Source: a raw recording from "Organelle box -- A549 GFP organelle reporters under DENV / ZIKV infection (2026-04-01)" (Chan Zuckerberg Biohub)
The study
Live human lung adenocarcinoma A549 cells, each well carrying one GFP-tagged organelle marker (SEC61B, TOMM20, EEA1 or CLTA), were filmed uninfected or after Dengue or Zika virus was added, in two replicate wells per condition. Filming began a few hours after virus was added to the infected wells; the dose is not given.

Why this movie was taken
It is one uninfected control field (well D1) from a collection of many fields, made so that infected and uninfected cells with the same marker can be compared; it was not chosen for any event. Left: GFP-tagged CLTA, a marker for clathrin-coated vesicles, as a spinning-disk confocal maximum projection that may not span the whole cell depth (gamma 0.7, fixed contrast; the brightest parts can saturate). Right: label-free phase, one plane, reconstructed from brightfield. Four frames, at 0, 6, 12 and 18 h after the first; 0.352 µm per pixel. No correction for bleaching, drift or focus was added, and cells can move, divide or detach unseen between frames. No nuclear or infection channel is shown.

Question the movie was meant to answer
Without virus, how are the CLTA signal and the cells' shape, number and spacing arranged, and do they change or stay the same over 18 h?

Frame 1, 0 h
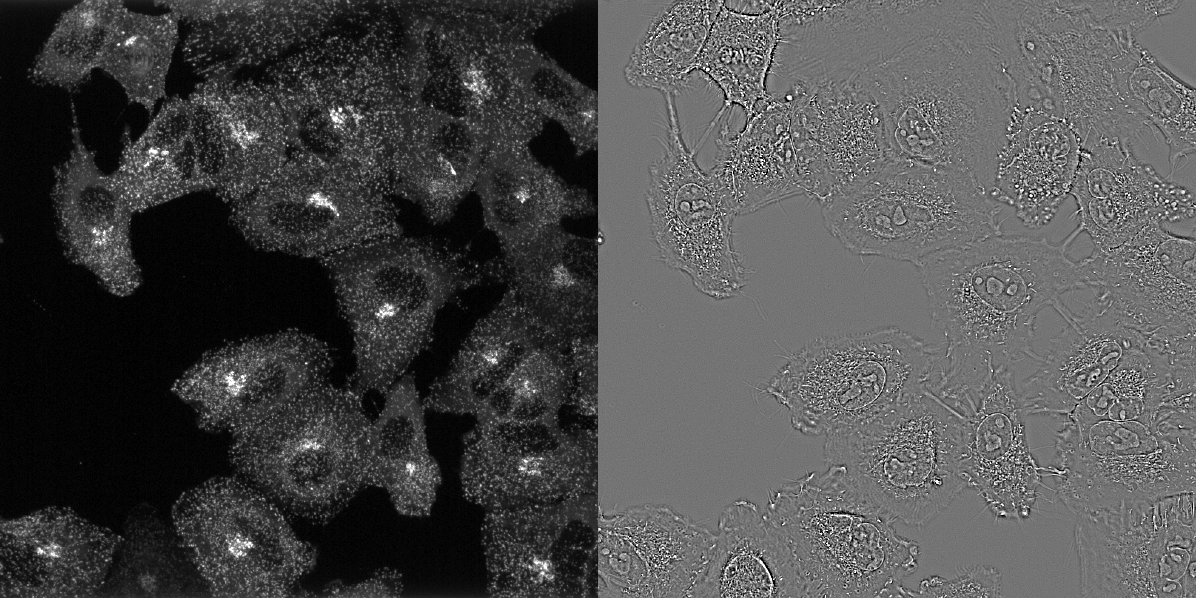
These A549 lung epithelial cells are running normal clathrin traffic, the baseline against which virus-exposed wells will be compared. Clathrin light chain A joins heavy chain in triskelia, which assemble into coats that bud cargo vesicles from the plasma membrane, the trans-Golgi network and endosomes. In other cell types, coated pits last about a minute and flat plaques several minutes [PMC2731173], so frames 6 h apart can show only how the population of coats is arranged. Dengue and Zika viruses commonly enter by clathrin-mediated endocytosis [PMC2592694, PMC6500006], hence the interest in this marker.

At 0 h nearly every interphase cell carries hundreds of fine CLTA puncta out to its margins, probably coated pits and vesicles, plus a dense cluster beside the nucleus, probably trans-Golgi and nearby endosomes. The haze between puncta probably includes unassembled cytosolic clathrin. Nuclei appear as dimmer areas, with puncta over them because the projection includes membrane above or below. One cell at the lower edge has very little CLTA signal, suggesting uneven expression of the tag.

One cell in the upper left is already in mitosis, probably prometaphase or metaphase. Its nuclear shadow is gone, phase shows a bar of condensed chromosomes, and faint CLTA fibres run across that bar, probably clathrin on spindle microtubules. It has concave sides and fine attachments, and still keeps a bright CLTA patch beside the spindle.

The other cells, roughly two dozen, form a subconfluent, mostly well-spread sheet with prominent nucleoli and thin lamellae around a large cell-free gap. In two cells bordering it, the juxtanuclear cluster lies toward the end extending into the gap, consistent with migratory polarity, though one frame cannot show movement.

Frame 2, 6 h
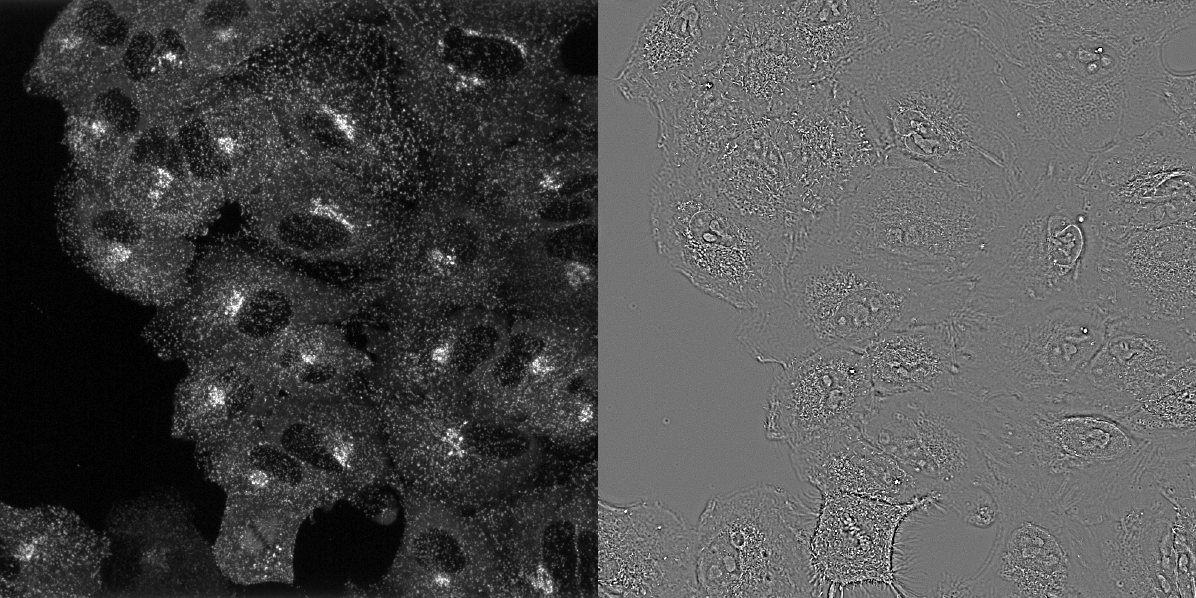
The A549 cells have spread and moved together, so cell-free area has fallen from about 30% to 17% of the field. The bay between the upper and middle cells is closed, most smaller gaps have disappeared, and the remaining gap is bordered by broad lamellae. Actin-driven protrusion at free edges probably did this, with growth perhaps contributing, since there are now a few more nuclei. Two separate nuclei lie where the mitotic cell was at 0 h, consistent with its having divided, but identities are hard to follow across 6 h and entry from outside the field cannot be excluded.

Near the lower edge, another cell is in metaphase, seen side-on. Its CLTA forms two broad hazes on either side of a narrow dark line, and phase shows chromosomes along that line: a spindle flanking its chromosome plate. In other cells, clathrin binds spindle microtubules with TACC3 and ch-TOG and helps stabilise them. Its juxtanuclear cluster has become scattered bright patches, as expected if the Golgi has dispersed. The cell has pulled in to concave sides anchored by retraction fibres, leaving a hole beside it. In other cells, focal adhesions come apart at mitotic entry and leave such fibres [PMC9106588].

Interphase clathrin organisation persists through the rearrangement: puncta still fill the spread cells, and most keep a compact juxtanuclear cluster. Cluster direction is mixed among gap-bordering cells, weakening the case for consistent migratory polarity. The low-CLTA cell remains dim, supporting stable uneven expression.

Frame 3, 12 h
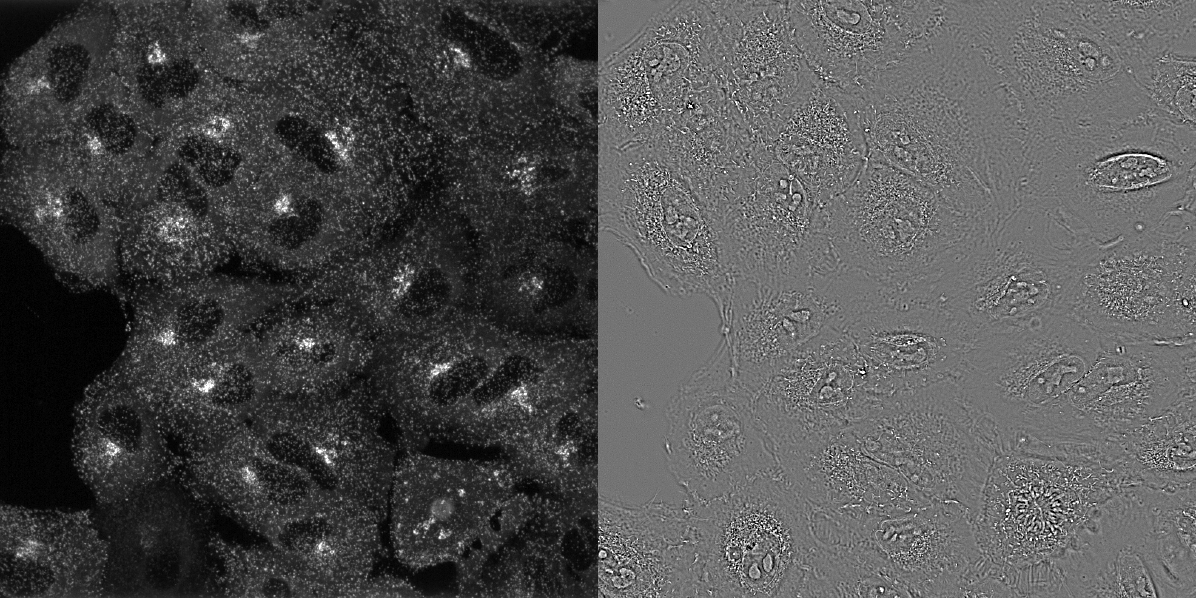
The sheet is now advancing into the remaining gap by whole-cell migration: nuclei behind the free edge have shifted toward the gap along with its margin, and the gap has shrunk from about 6,500 to 2,800 µm² within the field. A smooth concave edge between two bulging fronts suggests actomyosin tension where cells move apart. Of four front cells, only two clearly carry their CLTA cluster on the side facing the gap and the others carry it sideways, so support for migratory polarity is weak.

Near the lower edge, one cell is in mitosis, probably prometaphase or metaphase seen along the spindle axis, because phase shows a radial rosette of chromosomes. Its compact juxtanuclear cluster is replaced by scattered bright patches, consistent with mitotic Golgi dispersal. A round CLTA haze in the rosette's centre is probably spindle clathrin viewed end-on, matching the two half-spindles seen side-on in the metaphase cell at 6 h.

That earlier metaphase cell is gone. Spread cells cover its place and the adjacent hole, and two nuclei near its former position could be its daughters, though no frame shows the division. Interphase puncta and clusters otherwise persist.

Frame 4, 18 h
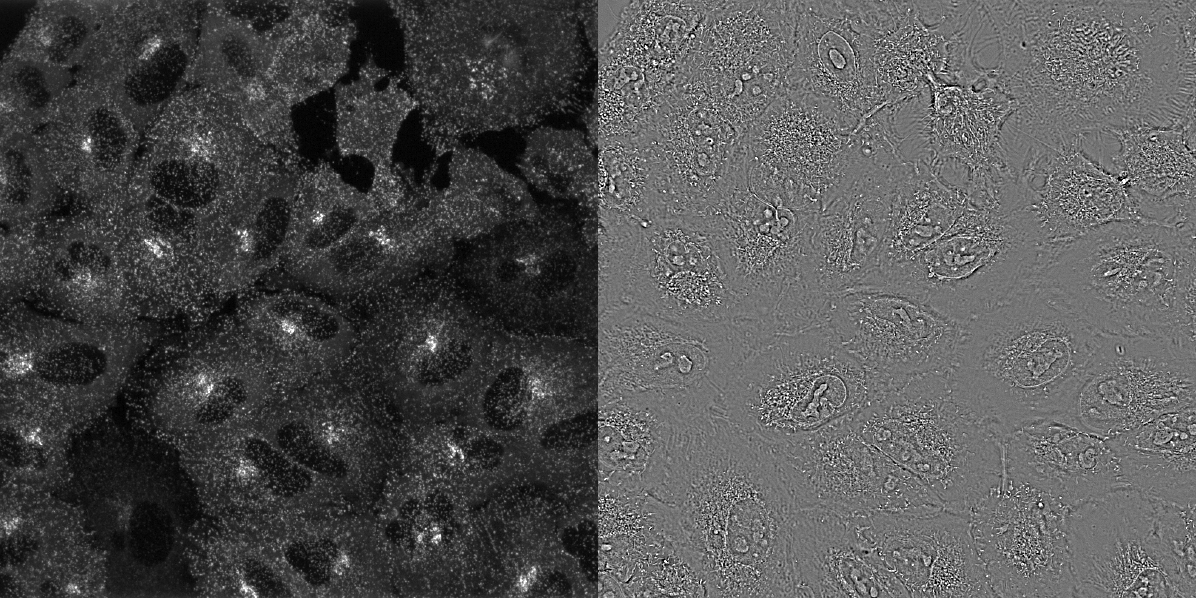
The A549 sheet has closed its old gap while opening small new ones elsewhere, leaving only about 2% of the field cell-free. Cells with broad, puncta-rich lamellae now fill most of the former space. Two probably came from the front: their likely nuclei have shifted into it, one still with its CLTA cluster on the advancing side, although cells from outside the field may have met them. The low-CLTA cell stays dim and has itself spread toward the former gap.

In the upper right, a large, still broadly spread cell is in mitosis, probably prometaphase. It has no nuclear shadow, phase shows radiating chromosomes, and two hazy CLTA foci about 10 µm apart among them are probably the two halves of a spindle. Its juxtanuclear cluster has loosened into scattered patches.

Beside it, several cells have pulled inward, leaving holes crossed by thin attachments. They resemble mitotic cells in their concave outlines, but show neither a chromosome plate nor spindle CLTA. They lie mostly as touching pairs without clear nuclear outlines or compact clusters, so recently divided daughters are possible, as is contraction with loss of adhesion.

Where the mitotic cell was at 12 h, a spread cell has a lobed nuclear shadow around bright CLTA. If it is the same cell, mitosis may have ended without clean division, but its identity is uncertain and interphase A549 nuclei can also be lobed.

Most interphase cells keep their puncta and juxtanuclear clusters, so clathrin organisation is stable over 18 h while the uninfected sheet keeps remodelling and dividing.

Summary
A549 cells continually assemble CLTA-containing clathrin coats that carry cargo from the plasma membrane, trans-Golgi and endosomes. Individual coats turn over far faster than the 6 h sampling, so the movie shows how coats are arranged, not how quickly they traffic. Throughout, interphase cells keep dispersed puncta and usually a compact cluster beside the nucleus, probably trans-Golgi and nearby endosomes.

The sheet itself changes. At 0 h it borders a large gap and about 30% of the field is cell-free; spreading and migration reduce this to about 17% at 6 h and 7% at 12 h. By 18 h cells occupy the former gap and only about 2% is empty, including new holes beside contracted cells in the upper right.

Each frame also catches one clearly mitotic cell in which CLTA marks a probable spindle: faint fibres across a chromosome bar at 0 h, two half-spindles flanking a plate at 6 h, an end-on haze inside a chromosome rosette at 12 h, and two foci among radiating chromosomes at 18 h. From 6 h on, these cells' juxtanuclear clusters are scattered, consistent with Golgi dispersal. No division is seen through to its end.

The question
The movie answers this partly. All four frames show that, without virus, CLTA puncta and juxtanuclear clusters remain the usual interphase arrangement, while mitotic cells move part of their CLTA to the spindle. Cell shape and spacing do change: 6 h shows spreading and gap filling, 12 h an advancing front, and 18 h closure of the old gap with small new holes. Nuclei become more numerous, from about two dozen to the mid-thirties by eye; division probably contributes, since each frame contains a mitosis, but entry from outside cannot be separated. Nuclear shadows also become clearer after 0 h, perhaps through flattening, though focus could contribute. The typical CLTA level over cells shows no clear trend, but without bleaching or focus correction small changes cannot be judged. Vesicle dynamics remain unresolved, and one field cannot define normal variation between wells.

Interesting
1. CLTA very probably sits on the mitotic spindle in these cells. The 6 h metaphase is the clearest case, with two CLTA hazes either side of the chromosome plate, and the 0, 12 and 18 h cells fit the same reading at other angles or stages. Confidence is high for 6 h and moderate for the others. In HeLa cells, CLTA tagged at its own gene also marks the spindle [PMC7875487]. Imaging with tubulin and TACC3 markers, then depleting TACC3, would test whether the same complex holds it here. Comparisons with infected wells should separate mitotic cells, because their loss of the compact cluster and concave shape could be mistaken for a virus effect.

2. At 18 h a cell near the 12 h mitosis has a lobed nuclear shadow around bright CLTA. Mitotic exit without clean division could produce this, as could an unrelated cell with a folded nucleus or closely apposed daughters; lobed nuclei also occur in another uninfected well. Confidence is low. Imaging every few minutes with histone and membrane markers would establish its lineage and whether cytokinesis failed, and would also show whether the contracted pairs at 18 h are new daughters.

3. One cell near the lower edge appears to stay CLTA-dim in all four frames yet remains spread and extends toward the closing gap. Low or silenced tag expression is likelier than absent clathrin; I am fairly confident of the dimness, less so of its cause. Antibody staining for total clathrin alongside GFP would separate these, and transferrin uptake would test whether endocytosis is normal. Dim cells also appear in another uninfected well, so whole-field CLTA intensity would partly report expression.

